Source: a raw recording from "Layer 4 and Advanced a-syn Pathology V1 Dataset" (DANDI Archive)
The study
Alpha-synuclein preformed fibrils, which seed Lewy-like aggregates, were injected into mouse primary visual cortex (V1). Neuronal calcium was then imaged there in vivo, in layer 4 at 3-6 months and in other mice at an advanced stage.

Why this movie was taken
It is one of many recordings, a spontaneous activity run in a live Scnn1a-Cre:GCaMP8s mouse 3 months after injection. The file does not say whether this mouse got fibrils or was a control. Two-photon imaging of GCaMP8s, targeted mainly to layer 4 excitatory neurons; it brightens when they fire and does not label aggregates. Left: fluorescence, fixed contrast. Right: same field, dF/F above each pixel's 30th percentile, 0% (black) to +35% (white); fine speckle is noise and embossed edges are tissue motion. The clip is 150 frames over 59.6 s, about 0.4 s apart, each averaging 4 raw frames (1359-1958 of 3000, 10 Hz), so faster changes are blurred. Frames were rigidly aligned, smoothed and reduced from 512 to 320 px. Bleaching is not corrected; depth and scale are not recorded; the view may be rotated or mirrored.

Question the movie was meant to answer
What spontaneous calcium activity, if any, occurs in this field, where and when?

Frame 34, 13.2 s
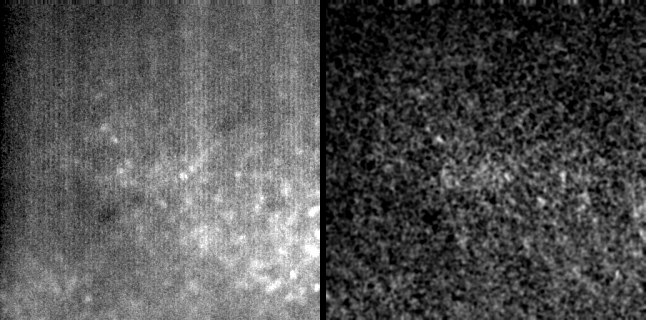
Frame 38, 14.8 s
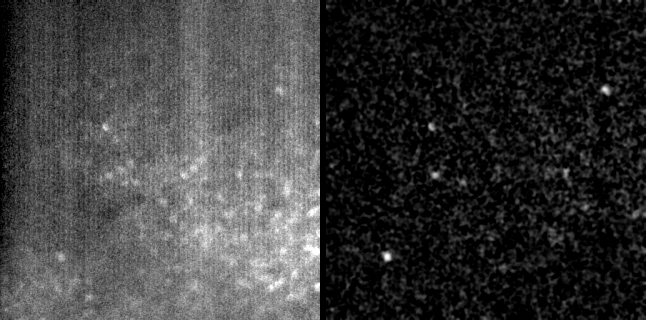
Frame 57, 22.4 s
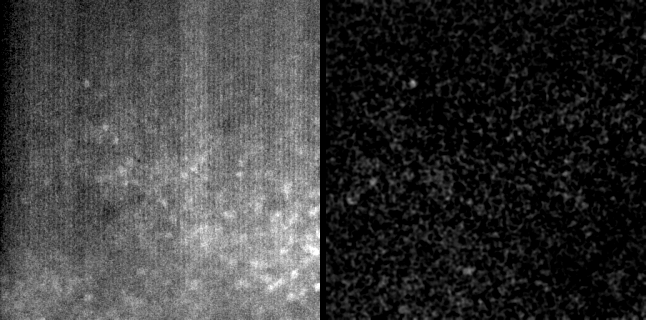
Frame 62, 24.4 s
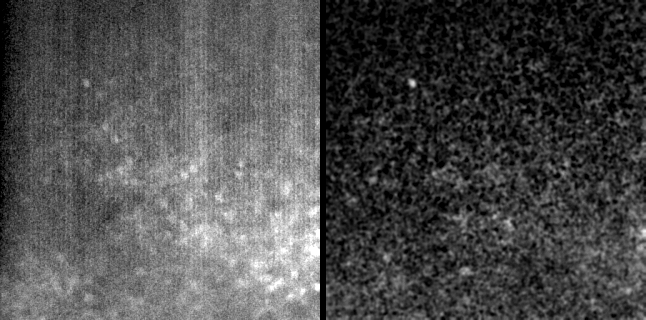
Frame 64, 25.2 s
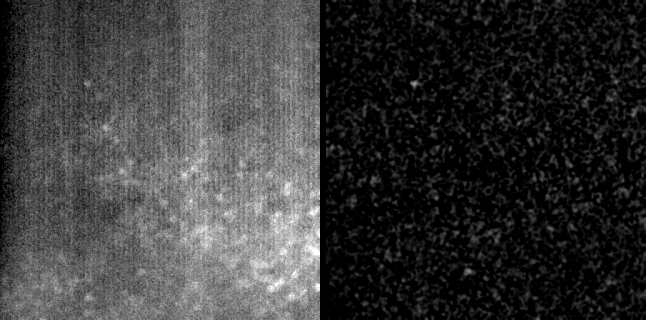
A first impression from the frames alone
Compact neurons often light up just after a field-wide diffuse rise, not during it. Seen in frames: four of the five largest diffuse rises named in the notes are followed within about 0.4-1.6 s by strong compact signals while the haze is falling. Haze at 13.2 s precedes the distant spots at 14.4-14.8 s; 32.4 s precedes the border burst at 32.8 s; 48.4-48.8 s precedes the burst beside the cluster at 49.2-49.6 s; 57.6 s precedes the flares at 58.4-59.6 s. The notes treat haze and firing mainly as independent. Established knowledge: arousal and subthreshold input can change neuropil calcium and spiking in V1. Inference: the haze may mark a shared input or arousal event that recruits a different small set of neurons each time. A common movement could also cause both, spots are easier to see on low haze, and this order was noticed after the fact. Strong bouts also begin without a large haze peak (20.4, 26.8, 34.0 s).

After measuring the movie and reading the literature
Neurons light up with the haze, not after
In mouse visual cortex the faint field-wide glow and the flashes of single cells tend to come up together, and the impression that cells flash just afterwards rests on a few bouts in one clip and was absent in five other clips.

The reader saw neurons in layer 4 of mouse visual cortex light up just after, and not during, a diffuse rise of the whole field. Three tests that would settle cause cannot be run here: z displacement, the raw 10 Hz frames, and pupil or running. I could test timing, using brightness away from detected cells and the onsets of surround-subtracted compact signals.

The haze is real. It spans about 12%, follows the tissue, and its pattern differs between events, which argues against a plain laser or detector flicker without excluding it. Motion in the plane and image similarity explain 12%. That it is neuropil or out-of-focus calcium is inference.

The claimed order mostly fails. Of 12 haze peaks in this clip, 5 are followed by a cell onset within 1.6 s, when chance gives 4.1 (p=0.40), and just 3 are 'after but not during'. Of 10 bout starts, the haze maximum is in the same frame in 5, earlier in 2 and later in 3. Cells also switch on inside the haze frames.

The evidence for the reader is that the 22 clearest onsets sit later than the haze more than circular shifts allow (p<0.008), with 12 onsets after the peaks and 2 before. This survives motion regression and every neuropil weight. But it goes with a looser threshold, reverses when each bout counts once, and drops to p=0.08 without the final bout. That bout holds 7 of the 22 onsets and is cut off by the clip's end, so the excerpt may contribute.

Five other movies, two from the same mouse, gave 136 to 404 onsets each. None shows cells following haze. Four show same-frame coupling, though the excess is small in one of these, and in two movies cells tend slightly to precede the haze, the reverse of the claim.

Visibility is not the cause, as artificial spots are found slightly better on bright haze. Compact signals do outlast the haze: about half remains 1.6 s after onset while the haze has fallen to or below baseline in most movies. This would make cells look late to the eye.

I commit, at about 70%, to haze and cells rising together at 0.4 s resolution with cells fading more slowly; order within 0.4 s is hidden by averaging. The nearest known result is neuropil leading somata, and decaying faster, in striatum (PMC6338468); coherent V1 neuropil is known (PMC5519560). No source paper was found. Fibril effects cannot be judged, since injection is not stated.

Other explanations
1. Ordered recruitment, haze leading firing by 0.4-1.6 s: for, 22 onsets in the main clip, p<0.008, and 12 onsets after versus 2 before the 12 peaks; against, 5 of 12 peaks (p=0.40), lost per bout and at loose threshold, 0 of 5 movies, no subsample of 22 from them reached 1.51. About 5%.
2. Chance clustering in 10 bouts makes the main-clip skew: compatible with the best explanation and the preferred account of the skew itself.
3. Cells leading or filling the haze (their own out-of-focus light): for, onsets precede haze in two movies and ROI surrounds share light; cannot be excluded here. About 10%.
4. Tissue motion or focus: in-plane residual SD 0.25 px, 12% of haze variance; z not measurable. About 7%.
5. Laser power or detector gain: for, one global component, R2 0.78; against, pattern differs between peaks and coupling to surround-subtracted onsets. About 5%.
6. Spots easier to see on low haze: against by injection. About 3%.

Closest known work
Nearest: PMC6338468 (passages opened): striatal cholinergic interneurons, GCaMP6s microendoscopy. Somatic events, after annulus subtraction, are preceded by a neuropil rise beginning about 2 s earlier, and neuropil decays faster than somata (44 cells). Same: the order the reader proposed and the faster fading of diffuse signal. Differs: striatum, one-photon endoscope.
PMC5519560 (passages opened): mouse V1 layer 2/3 neuropil is highly coherent over at least 200 um and follows the mean of cells more than single cells. Differs: visual stimulation, layer 2/3; no haze-then-cell lag in the passages read.
PMC8643497 (passages opened): fibril-seeded mice, S1 layer 2/3, raised spontaneous activity and whisking-related synchrony; no neuropil lag in the passages read.
Left as new: only the same relation in layer 4, without an established lag.

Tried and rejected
Cross-correlation of compact-signal amplitude with haze seemed to support a lag in several movies; rejected as evidence of order because slow decay gives the same skew, and onset timing there peaks at lag 0. Detection bias rejected by injection, over-subtraction of neuropil by varying the weight, in-plane motion by regression. A count per haze peak and decay comparison were added. A check failed on a library keyword. Projection and excerpting: no depth projection is stated; each frame averages four raw frames, so order below 0.4 s is invisible and true lags may merge into lag 0; the clip is 20% of the run, and its last bout, cut off by the clip's end, carries 7 of 22 onsets, so excerpting could have produced part of the skew. The right panel's baseline is taken from this clip; I used the left panel for all timing.

